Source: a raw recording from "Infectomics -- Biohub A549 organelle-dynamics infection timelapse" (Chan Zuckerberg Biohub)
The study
Live A549 human lung adenocarcinoma cells carrying fluorescent reporters are imaged in 3D over time on Mantis, a combined label-free and light-sheet fluorescence microscope, under three conditions: uninfected, dengue virus at MOI 5, and Zika virus at MOI 5. Each condition has 81 fields from one well; fields of a well can overlap, so they are not independent replicates.

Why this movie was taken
It is one field of the dengue well (B3), part of a systematic collection and not chosen for what it shows; it may be uneventful. Left panel: fluorescence, green = CAAX-mScarlet (plasma membrane), magenta = H2B-IFP (nucleus). Right panel: label-free phase of the same field, one plane. No channel reports which cells are infected. There are 11 frames, 120 min apart, from 5 h to 25 h after infection (taking the archive's 'hours post perturbation' as the first frame); 0.260 µm per pixel. Fluorescence is a projection that may not span the full cell depth, shown at gamma 0.7 with fixed contrast; the brightest parts can saturate. Bleaching, drift and focus are uncorrected.

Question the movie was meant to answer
What, if anything, changes in the shape, membrane, nuclei, number and behaviour of cells exposed to dengue virus over this period, and does it differ from uninfected or Zika fields?

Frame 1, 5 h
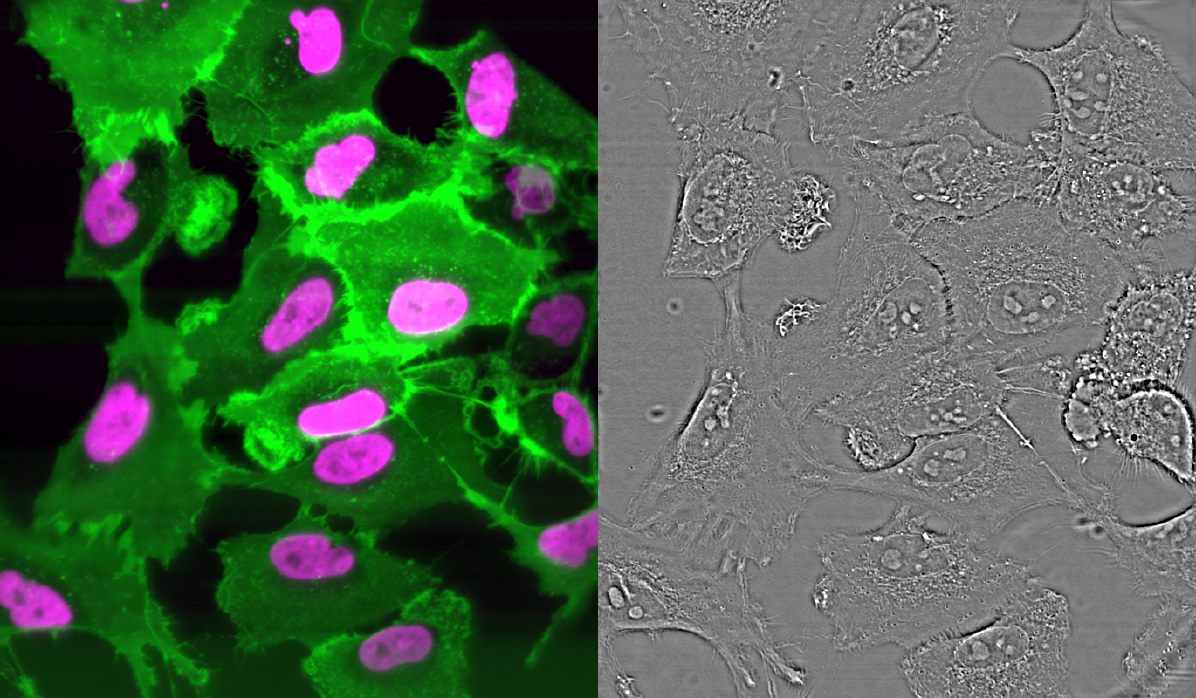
These A549 cells, a lung adenocarcinoma line, form a loose, motile epithelial sheet. CAAX-mScarlet is anchored by its lipid tail to the inner plasma membrane, so it reports edges, protrusions and some internal membrane; H2B-IFP marks chromatin. Dengue is known to enter by endocytosis, fuse in acidic endosomes, then translate and replicate its RNA on remodelled ER. At 5 h, infected cells would probably be early in that program, with little new virus made. Neither reporter marks the ER or the virus, so the movie tests only for later consequences: rounding, blebbing, nuclear condensation, or altered division and movement.

For now most cells look healthy and in interphase: they are flat and well spread, with nucleoli clear in phase and no mitotic figures. Most nuclei are smooth ovals, but about five of the roughly sixteen are lobed or indented, and small H2B bodies sit beside two. At 5 h this variation suits the chromosomal instability common in cancer lines better than a viral effect. Fine spikes fringe the cell edges, and CAAX is brightest where neighbours meet, probably because membranes overlap or fold there. Ruffled CAAX-rich bodies without H2B are probably cell remnants or raised ruffles. A few rounded, granular cells at one side may be stressed or loosely attached, but nothing here ties them to dengue.

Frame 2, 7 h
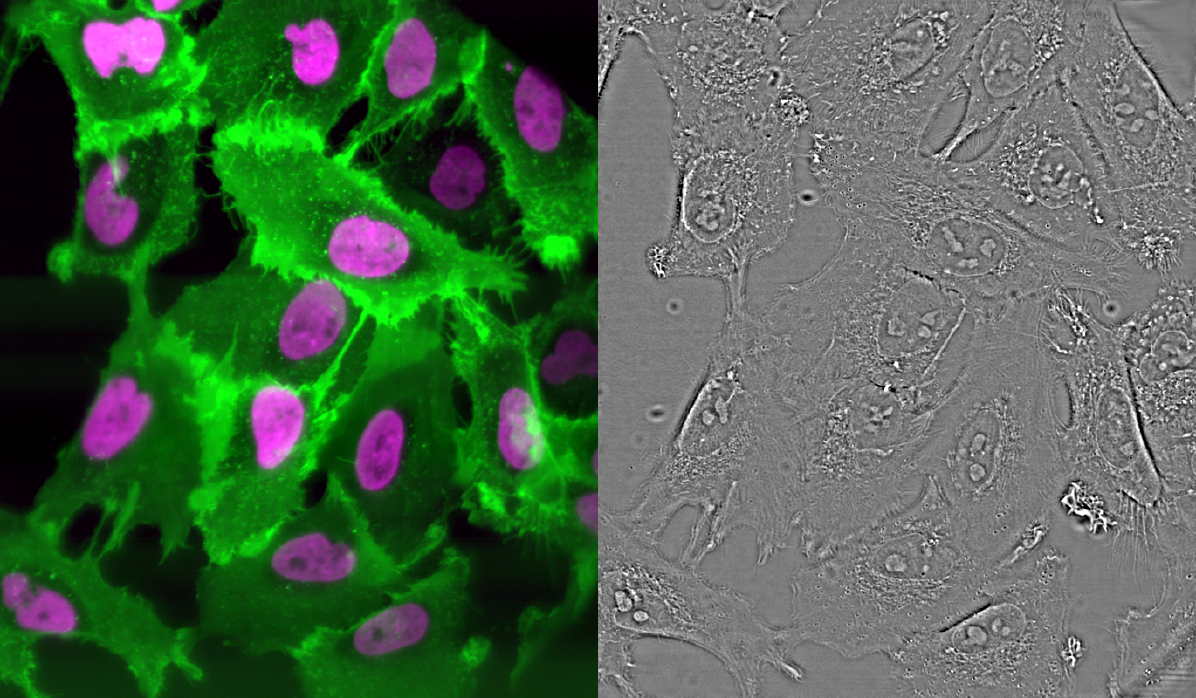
The sheet is rearranging through cell migration, with little sign of damage. The central CAAX-rich cell has crawled about 22 µm, roughly a nuclear length, with its broad end leading and a tapered, spiky end behind. This polarity fits actin-driven spreading at the front, with retraction fibres left as the rear detaches. Below it, two closely apposed cells appear to have separated, their nuclei now farther apart and reoriented, though two-hour gaps make identities uncertain.

At the granular side, a previously compact cell now appears spread, with a long nucleus and a fringe of fine spikes. If it is the same cell, its rounding was reversible, which weakens my suggestion of stress. The ruffled bodies have also disappeared or changed position, so some may be transient ruffles or mobile debris.

A deeply notched, bow-tie-shaped nucleus has come into view in the flat cell above the left-hand one; that cell stays spread, so this is probably a lobed or overlapping pair of nuclei and not mitosis. I see no mitotic figure or apoptotic condensation. H2B dims in nearly every cell, by about a third where it was not saturated, so this is probably bleaching and not chromatin change. Such movement is common in A549 cells, so it cannot be assigned to dengue without the uninfected fields.

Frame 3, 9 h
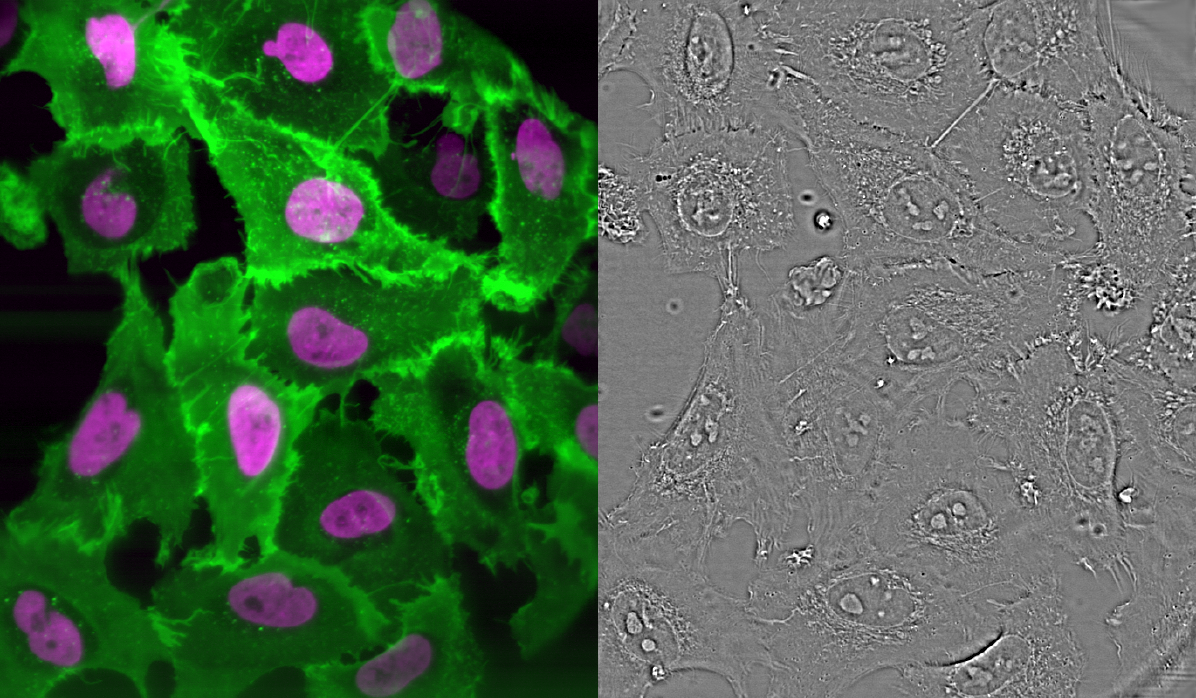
The cells continue to migrate and remodel their contacts. The central CAAX-rich cell's nucleus has advanced toward its former broad front, which now narrows into a wedge between neighbours. Actomyosin probably pulls the nucleus forward as the cell squeezes along them. The cell beneath has spread sideways, while the next nucleus has shifted away; small gaps now separate several cells.

Above, a neighbour's thick tapered tail at 7 h has been replaced by a thin, straight strand reaching the central cell. This is most likely a retraction tether drawn taut as the bodies separate; a tunnelling nanotube is possible but would need evidence of continuity.

A new lobed body in phase coincides with a CAAX rim without H2B, so it could be a raised ruffle or an adherent remnant. The ruffled CAAX-rich body beside the right-hand cell probably persists in a new position, favouring mobile material over disappearance. I see no mitotic figure, widespread rounding or pyknotic nucleus, so overt dengue damage is still not evident.

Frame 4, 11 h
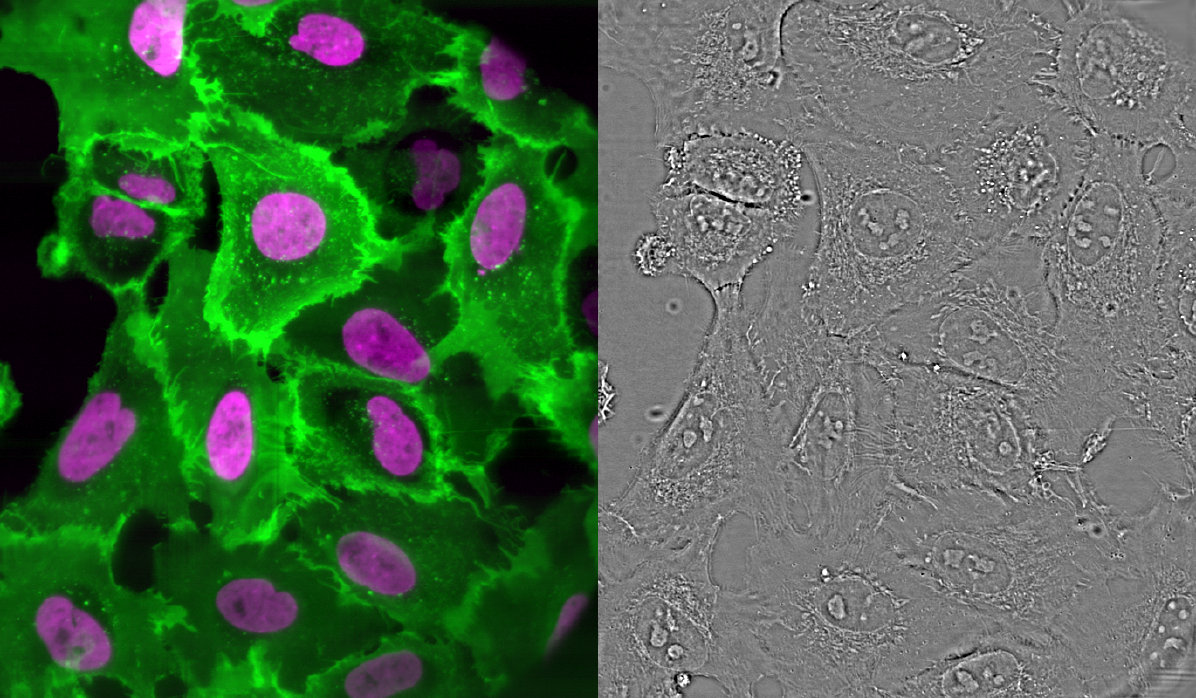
One cell has probably divided. The left-hand cell had a single indented nucleus and a broad, square footprint at 9 h. In its place are two smaller nuclei lying side by side, separated by a CAAX-marked boundary and a sharp phase cleft. Their granular, compact cytoplasm fits daughters still respreading after mitotic rounding. Mitosis and cytokinesis usually take about an hour, so the rounded stage could fall between frames. This would be the first division seen here, but it says nothing about dengue's effect without knowing whether the parent was infected.

The central CAAX-rich cell has withdrawn its wedge and spread instead toward the cells below, so its polarity is short-lived. The neighbour beneath has shifted aside and its nucleus has turned. The thin strand is gone, which favours a temporary tether. The dim nucleus nearby now looks more deeply lobed, perhaps from cytoskeletal force or rotation; its chromatin shows no pyknosis. The ruffled bodies have also gone from their 9 h sites, consistent with mobile or detached material.

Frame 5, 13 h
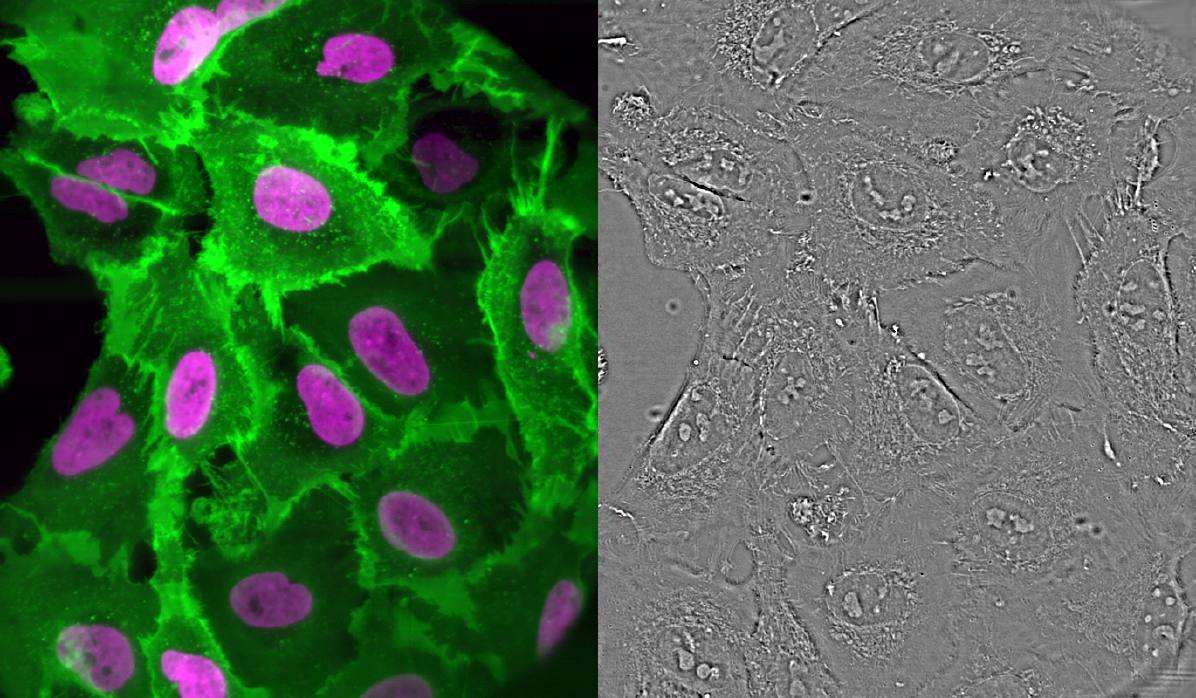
The two presumed daughters are completing re-entry into interphase, which strengthens the case for division. Both have flattened, their nuclei have lengthened in parallel along the CAAX-marked boundary, and phase shows nucleoli and less compact cytoplasm.

Elsewhere, migration dominates. The right-hand cell has moved down and outward, leaving a fan of spikes and a long CAAX strand behind it, probably retraction fibres still adhering at its old rear. A small H2B body travels beside its nucleus, as expected for a micronucleus. The cell beneath the central one spreads into the vacated space, while its lower neighbour moves in alongside and its nucleus loses its indentation. The dim nucleus is also less lobed, so at least part of its lobing was reversible.

The upper-right cell is no longer visible; it probably crawled out of view, though detachment is possible. A new granular, CAAX-rich body without H2B could be a remnant or debris. No visible nucleus is pyknotic, and nothing points specifically to dengue.

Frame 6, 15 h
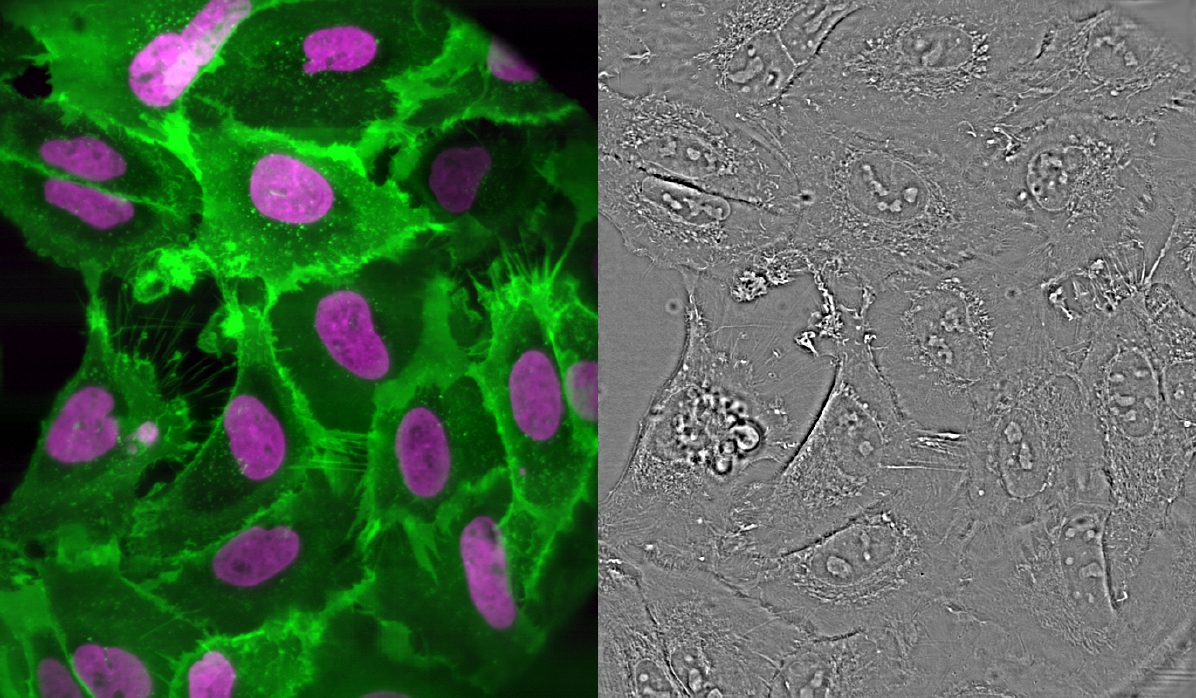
One cell has probably died by apoptosis, the first likely death in this field. The cell with the brightest H2B nucleus in the lower-left group at 13 h has no intact counterpart now. Beside its old position, phase shows a cluster of round, refractile blebs containing small, dense H2B bodies, as expected when caspases fragment a nucleus and cell. The cluster lies over the neighbour with the indented nucleus, which looks intact and may be engulfing it. The link to the missing cell is inferred across a two-hour gap.

Where that cell had been, the sheet has opened. Fine CAAX fibres and convoluted fragments without H2B line the gap, probably retraction fibres and remnants. Nearby, taut parallel fibres bridge two cells, probably as they part. A nucleus has reappeared at the upper right, making crawling out of view more likely than detachment there.

Dengue can kill A549 cells, but one death could also be background turnover.

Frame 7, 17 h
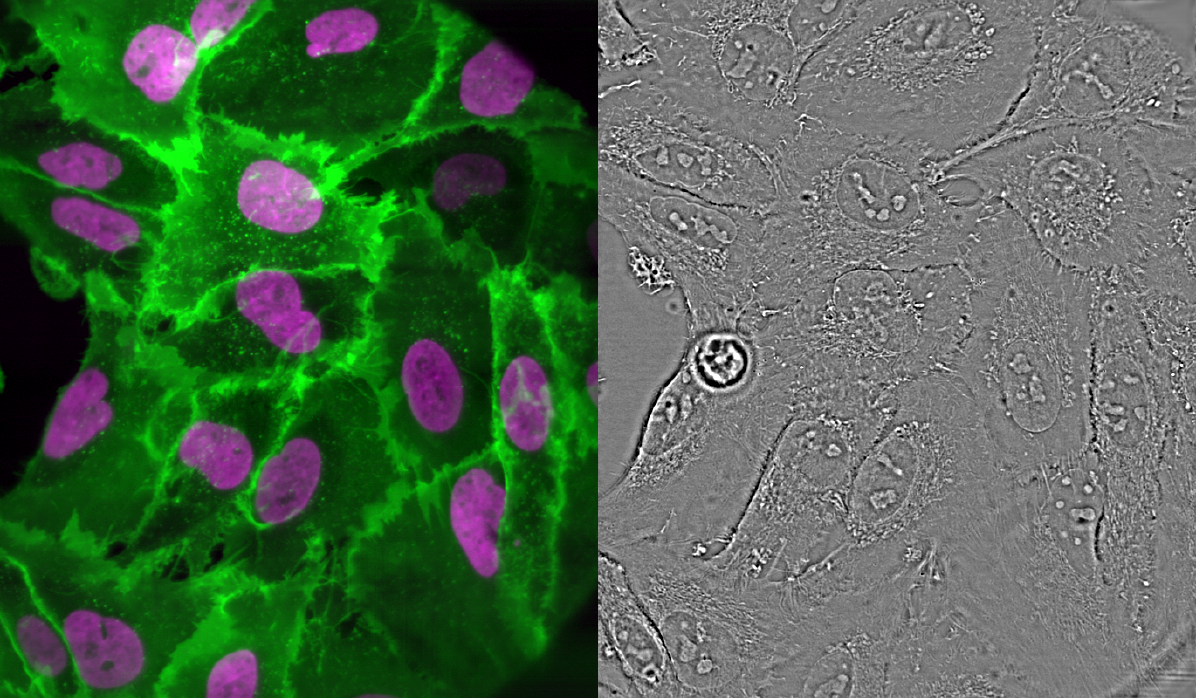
The sheet is closing the hole left by the presumed death, through migration. The central CAAX-rich cell has spread down into it, the cell beneath has moved in from the side, and two lower cells now lie side by side below. The fine fibres that lined the gap and the parallel bridging fibres are gone, as expected for transient adhesions. The incoming cell's nucleus has gone from kidney-shaped to waisted, with CAAX strands crossing one lobe; squeezing beneath overlapping membrane probably deforms it, since its chromatin looks uncondensed.

The spread-out apoptotic cluster is gone from over its neighbour's nucleus. In its place a compact, refractile sphere about 14 µm across sits at that cell's upper margin, probably the rounded remnant. It carries only a trace of H2B and no clear CAAX, so its reporters are degraded or it lies largely outside the fluorescence projection. The neighbour remains intact, and whether it holds the remnant on or inside itself cannot be told; engulfment is unproven.

The upper-right cell has re-entered with a long trailing process, supporting crawling over detachment. No new death or division is evident, so the loss is not spreading locally, and dengue's role remains untested.

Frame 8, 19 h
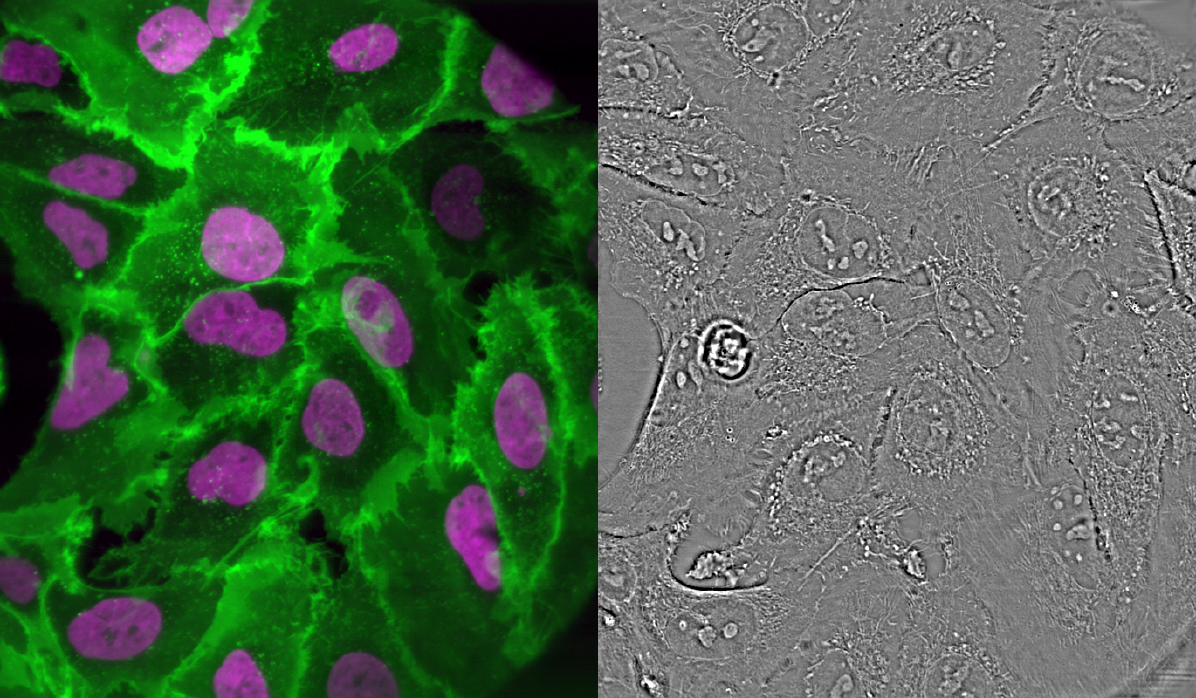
The cells are still trading places, and the repair of the earlier hole is continually remodelled. The cell to the right of the waisted-nucleus cell has probably crawled up beside the central one, and a lower neighbour has followed. As cells pull apart below them, two small gaps open, crossed by CAAX fibres; granular material beside them in phase is probably remnants or ruffled margins.

The waisted nucleus is now bean-shaped and free of crossing CAAX strands, so its deformation was largely reversible. The nucleus that moved up instead carries a swirl of CAAX, probably overlapping or folded membrane, though nuclear-envelope folds are possible. The presumed daughters' nuclei are no longer parallel, suggesting they now move more independently.

The refractile sphere persists near the indented nucleus, and a small, compact H2B body lies at its edge, which supports an apoptotic remnant carrying nuclear fragments. Its apparent host stays spread. I see no new death, mitosis or pyknosis, so overt dengue cytopathology remains unproven at 19 h.

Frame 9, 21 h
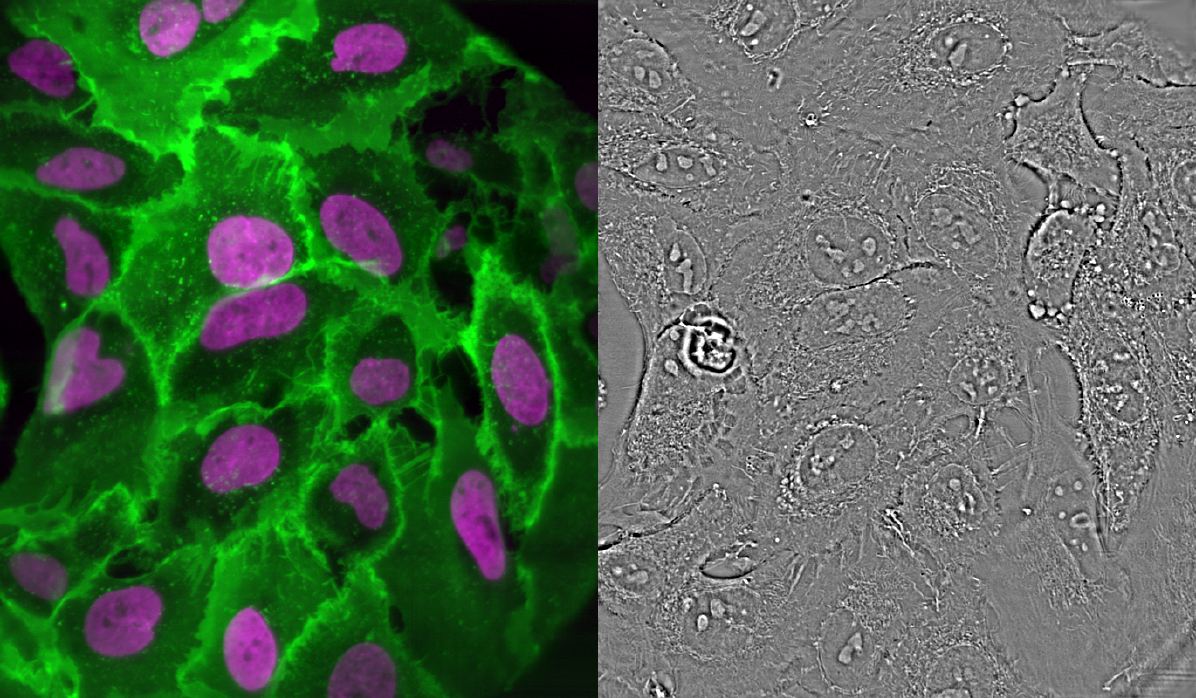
Two cells have probably divided, the second and third likely divisions here. The dim, kidney-shaped nucleus has been replaced by two smaller, equally dim nuclei, as expected if daughters split one parent's chromatin and inherit its weak H2B expression. Phase shows two compact, sharply edged cells with small blebs at their margins, and CAAX-lined gaps have opened around them. Mitotic rounding followed by incomplete respreading would explain this; damage is an alternative for the blebs, but neither nucleus looks clearly pyknotic.

Below the central pair, another nucleus of about 260 µm² is replaced by two of about 170 µm² in granular cells, with fibres and gaps between them. The two together carry about as much H2B as the single nucleus did, and each surrounding nucleus still has its own successor, so this too is probably a division, with the daughters already about 30 µm apart.

The cell that moved up beside the central one has lost the CAAX swirl over its nucleus, favouring transient membrane overlap or folding over envelope folds. The refractile remnant persists, now irregular, by the still-spread indented-nucleus cell. Some cells evidently still proliferate at 21 h, but whether these were infected is unknown.

